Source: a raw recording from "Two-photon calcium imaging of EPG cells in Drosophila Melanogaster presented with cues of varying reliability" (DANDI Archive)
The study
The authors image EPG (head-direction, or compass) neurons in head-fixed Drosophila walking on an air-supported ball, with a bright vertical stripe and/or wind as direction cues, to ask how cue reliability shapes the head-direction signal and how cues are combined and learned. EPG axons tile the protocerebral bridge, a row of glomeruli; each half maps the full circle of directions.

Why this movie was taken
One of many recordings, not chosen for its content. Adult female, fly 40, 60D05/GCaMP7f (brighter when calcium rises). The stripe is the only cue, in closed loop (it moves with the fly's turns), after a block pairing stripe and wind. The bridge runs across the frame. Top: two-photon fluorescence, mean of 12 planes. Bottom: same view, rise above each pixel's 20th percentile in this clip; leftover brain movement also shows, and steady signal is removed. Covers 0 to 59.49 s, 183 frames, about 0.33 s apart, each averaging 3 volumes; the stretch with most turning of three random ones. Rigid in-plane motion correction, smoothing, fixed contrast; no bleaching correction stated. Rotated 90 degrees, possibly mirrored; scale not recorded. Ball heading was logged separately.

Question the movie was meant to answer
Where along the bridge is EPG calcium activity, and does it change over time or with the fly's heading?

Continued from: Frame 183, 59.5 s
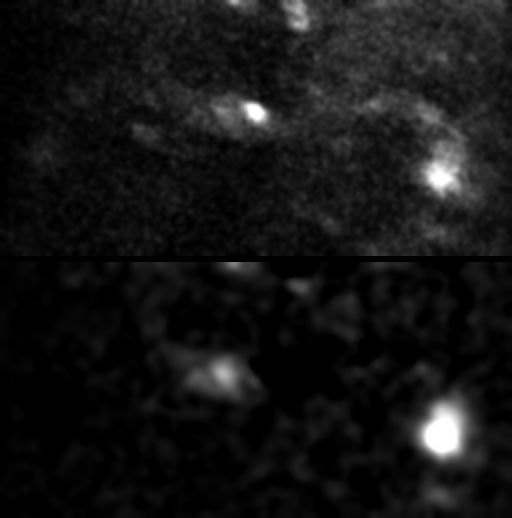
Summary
EPG neurons hold the fly's heading as one bump of activity on the ellipsoid-body ring, and their axons copy it into each half of the bridge. In other work, turning signals move this bump and visual cues anchor it.

Here, calcium mostly alternated between two complementary pairs. One was the brighter half's lateral glomeruli with the other half's medial ones (0.3, 3.9, 14.7, 30.7, 37.9, 59.5 s). The other was the brighter half's medial glomeruli with the opposite lateral end or next patch inward (11.8, 15.7, 35.6 s). These sites lie about three of eight glomeruli apart across the map's seam, a third of the circle or slightly more. Between them the bump often sat weakly on the seam itself, beside the midline and at the dim half's lateral end (7.5, 25.8, 31.7, 42–46 s). At 52–56 s activity broadened and may have travelled the long way round before refocusing. The bump then held the lateral site, with brief dips, to the end. The fly's turns account for many lateral-to-seam moves, but not for all visits to the medial site.

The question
The movie, with the ball log, largely answers this. EPG calcium lies in localized, roughly half-bridge-spaced peaks, and it changes over time. The best evidence is the contrast between 11.8 s (brighter half's medial glomeruli, opposite lateral end and next patch) and 59.5 s (brighter half's lateral glomeruli, opposite medial side). Coordinated exchange in both halves makes brain motion an unlikely sole cause, although it may alter amplitude.

Activity follows heading in part. The logged heading stayed within 54°. Seam activity rose when the heading was more negative (rank correlation -0.74 when calcium is read 0.3 s after the heading sample), and the lateral site was brighter when it was less negative (+0.56). This held in both halves of the clip and has the same direction as in this fly's wind recording. The medial site showed no such relation, and from 13.5 to 18.0 s the bump alternated between the main sites while sampled heading stayed within 6°. The log is sampled every 1.5 s, so quick swings could be missed, and stripe position is not shown.

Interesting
1. The bump jumps farther than the fly turns and is seldom mid-bridge. The mid-bridge glomeruli work, since they are the brightest in this fly's wind recording. The bump may slip relative to heading, or alternate between two candidate headings after the wind and stripe training. The mismatch is fairly sure, its cause unknown. Compare bump position with ball heading and stripe position at full rate, then rotate the stripe or use darkness.

2. Amplitude depends on where the bump sits. Glomeruli beside the midline are dim in both recordings of this fly, and amplitude showed no clear relation to net turning per 1.5 s. Dips such as 5.2 s came with faint seam activity, so they were probably small moves rather than lost drive. Confidence is moderate. Normalize each glomerulus with a calcium-insensitive red reference, then compare amplitude with turning and forward speed.

3. At 52–56 s intermediate glomeruli lit up in both halves, although the fly turned only about 20° and in the opposite direction to the apparent travel. The network may have lost focus, or the bump may have rotated without a turn. Confidence is low, because the signal is weak and the brain moved. Faster volumes, and repeats with a dim or absent stripe, could separate these.

